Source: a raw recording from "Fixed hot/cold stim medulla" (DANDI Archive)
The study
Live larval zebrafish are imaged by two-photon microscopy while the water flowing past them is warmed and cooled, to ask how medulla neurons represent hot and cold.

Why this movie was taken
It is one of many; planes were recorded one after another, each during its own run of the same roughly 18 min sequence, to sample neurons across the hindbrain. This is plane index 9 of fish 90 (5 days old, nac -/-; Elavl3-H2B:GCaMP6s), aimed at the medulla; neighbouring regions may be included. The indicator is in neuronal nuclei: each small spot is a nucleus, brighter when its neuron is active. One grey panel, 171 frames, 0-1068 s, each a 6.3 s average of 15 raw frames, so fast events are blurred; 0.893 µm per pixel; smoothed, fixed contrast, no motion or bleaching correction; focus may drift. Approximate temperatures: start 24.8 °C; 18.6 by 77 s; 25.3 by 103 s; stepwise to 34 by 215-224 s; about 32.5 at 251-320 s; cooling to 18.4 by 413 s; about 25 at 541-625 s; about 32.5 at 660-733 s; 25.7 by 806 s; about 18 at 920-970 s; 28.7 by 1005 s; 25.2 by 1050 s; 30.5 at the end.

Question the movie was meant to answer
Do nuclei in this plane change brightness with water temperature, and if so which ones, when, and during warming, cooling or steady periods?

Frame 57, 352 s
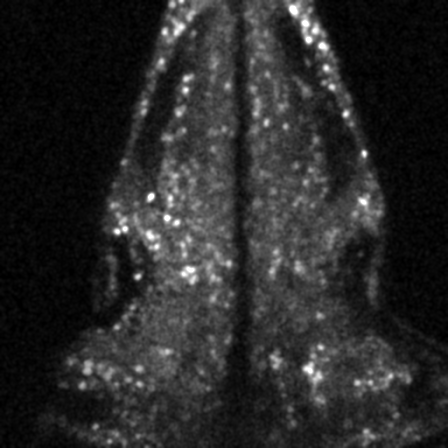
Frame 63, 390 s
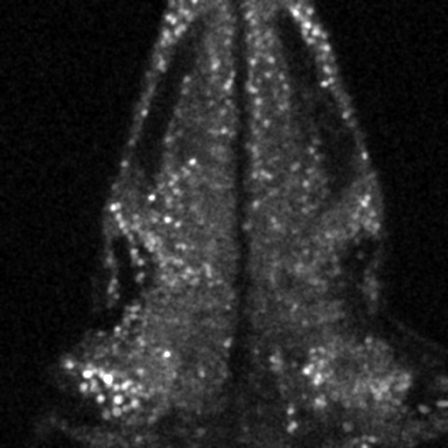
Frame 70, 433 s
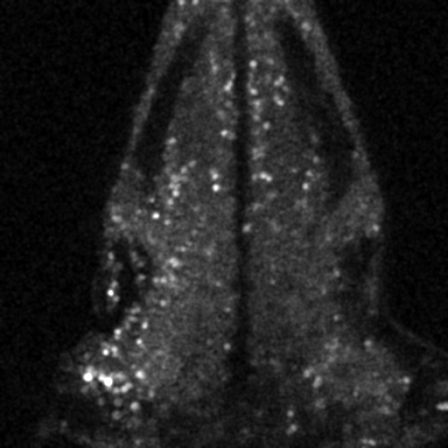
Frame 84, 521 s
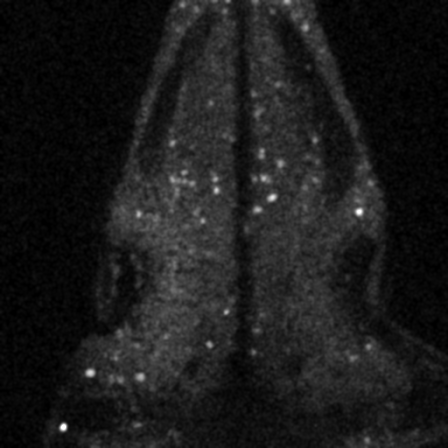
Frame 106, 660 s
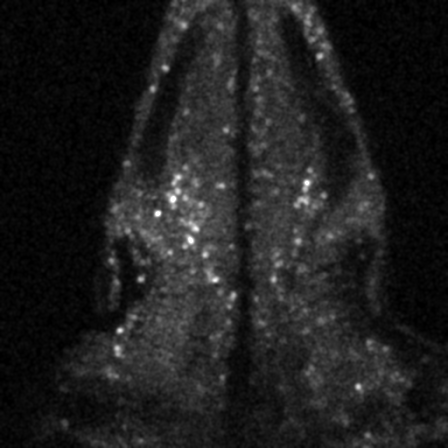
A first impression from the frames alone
Wing neurons that respond to cooling only after heat. Seen: the wing row brightens from about 351-364 s, while the water is still near 26-28 °C, and is the brightest group at 390-433 s. It returns more weakly at about 785-804 s, as water falls from about 32.5 to 26 °C. It is nearly silent when water falls from 25 to 18 °C in the first and third cold phases (57-88 s, 911-967 s). Established: thermosensory neurons can code level or rate of change. Inference: neither absolute cold nor cooling rate alone explains this. The cells may signal relief from heat, integrate a large fall, or become excitable through prior heat. Focus depth differs between these epochs, which is the main rival.

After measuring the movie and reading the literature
In one fish, neurons favour cooling after heat
In one larval zebrafish, many neurons at the imaged hindbrain's broad end brightened more when hot water cooled to lukewarm than when lukewarm water cooled to cold by about as much, but most were not silent in plain cooling, many were already active in the heat, and two other fish showed the opposite.

Three things stand against the claim and come first. The test of mechanism cannot be run: every heat period in these movies is long and ends in cooling, depth is not tracked and behaviour is not in the record. The effect is seen in one fish; two other fish, imaged in single planes at other depths with milder heat, went the other way (1 of 52 and 5 of 29 broad-end nuclei in favour). And 'only after heat' is wrong: in plane 7 just 13 of 68 nuclei were near silent in both plain coolings to 18 °C.

What remains is a preference. The row the first reader saw is real, brightest at 377-415 s and weaker at 782-810 s. Plane 9 alone cannot settle it, because its tissue texture flips between two focal states that coincide with the epochs compared. Plane 7 of the same fish shows a two-sided group whose nuclei can be found when quiet. Taking all 68 such nuclei, without choosing on their heat response, 55 brightened more when water fell from 32.3 to 25.7 °C than in either fall of about 6 °C to 18 °C, and 44 more than twofold, although the post-heat fall was the slowest; 13 did the reverse. At the broad end the same sense holds in four planes, 174 of 222 nuclei, some perhaps counted twice. In plane 9 it holds for 16 of 16 lower wing nuclei but only 2 of 15 at the upper edge. It is not confined to the wing: 217 of 344 nuclei elsewhere share it, less strongly.

The cause is open. A slow, delayed heat response with no part for cooling fits the plane 7 clusters best, and 49 of 68 nuclei are already at half their peak during the first heat. Against that, 37 of 68 rise by over half again in both post-heat coolings, but 31 do not, and planes 9 and 11 show this poorly (19 and 13 of 38). I lean slightly towards heat history plus some effect of cooling, at about even odds for the second part. Focus remains a rival at 15-20%: brightness differs at similar sideways shift, but shift is only a proxy for depth. Averaging, smoothing and clipping would not create this order of responses.

The nearest work I opened reports slow heating and slow cooling cells in larval zebrafish, with 10 s of history. What may be new is a dependence on starting temperature over a minute or more, in one fish. An important earlier brain-wide paper could not be opened. Equal coolings from 34, 30 and 25 °C after short and long heat, in volumes with tail tracking, would decide.

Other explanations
1. Slow, delayed heat response, cooling irrelevant: about 40%. For: best fit among simple models; 49 of 68 nuclei at half peak in hot 1. Against: 37 of 68 rise over 1.5x in both coolings; dip near 320 s, then a second climb.

2. Focus drift as the whole explanation: about 15-20%. For: two focal states in plane 9; wing shifts up to 5 px and lags temperature; xy shift and texture are only proxies for depth, and texture between compared plane 7 epochs is moderate (0.56-0.66 late hot to third cooling, 0.32-0.57 second-cooling epochs to fourth-cooling epochs). Against: at similar shift, brightness differs (right side, -1.5 px at 420-445 s 4.1x, -2 px at 880-920 s 1.6x, -2.2 px at 150-215 s 1.3x); nuclei are visible when quiet; planes at several depths agree.

3. Brain-wide arousal, movement or heat stress: about 25% as a main contributor. For: the effect is not confined to the wing (elsewhere in fish 90, 217 of 344 nuclei favour the third cooling, 121 of 344 twofold; broad end 174 of 222, 129 of 222); this fish was heated most, to 34 °C; no behaviour in the record. Against: enrichment at the broad end, repeated recovery between runs.

4. Ordinary cold-level or cooling-rate cells: do not explain the majority (under 5%), but explain the minority: 13 of 15 upper-edge plane 9 nuclei and most nuclei in the other fish.

5. Indicator slowness: may delay by seconds; unlikely to give 50-100 s (inference).

These overlap and need not sum to one.

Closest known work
NEAREST OPENED: PMC10310322 (passages read): larval zebrafish, nuclear GCaMP6s, two-photon, random laser heat; neurons with slow-heating and slow-cooling receptive fields and nonlinear stimulus responses, with history limited to 10 s. Same: slow and nonlinear temperature coding in zebrafish. What is left as new: dependence on the starting temperature for matched flow coolings, over about a minute or more, at the broad end of this field, in one fish.

PMC12151342 (opened; only reference-list passages matched): active against passive temperature change; nothing matching seen.

PMC9946826 (passages read): mouse insular cortex, cooling responses reflect the size of change from all adapting temperatures tested; ours depend on start temperature.

PMC11332243 (opened, no match): human warm-cool contrast; analogy only.

PMC10624821 (abstract only): fly ON responses independent of absolute temperature.

PMC5985529 (zebrafish brain-wide heat paper): could not be opened, so prior report there is not excluded.

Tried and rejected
Placing plane 9 epochs in depth by texture against planes 6, 7 and 11: matches were mostly 0.1-0.4, up to 0.63 in plane 11, so depth could not be assigned. Block classification by temperature model labelled most of fish 90 'slow heat' and is not specific. A check chose nuclei with hand-set thresholds that partly select for the effect, so its counts and medians are not used as evidence; checks replace it without selecting on the post-heat response. My first wording, 'only after heat' and 'a separate wing group', was dropped: most nuclei respond weakly to plain cooling and the effect extends outside the wing. Measurements were on 6.3 s averages of one optical plane, smoothed, gamma-coded (inverted) and clipped. Averaging and smoothing do not create an order of responses lasting tens of seconds; clipping shrinks rather than makes the difference (under 0.6% of pixels per frame); one plane with drift could produce it, and is rival 2. No repeated frames.

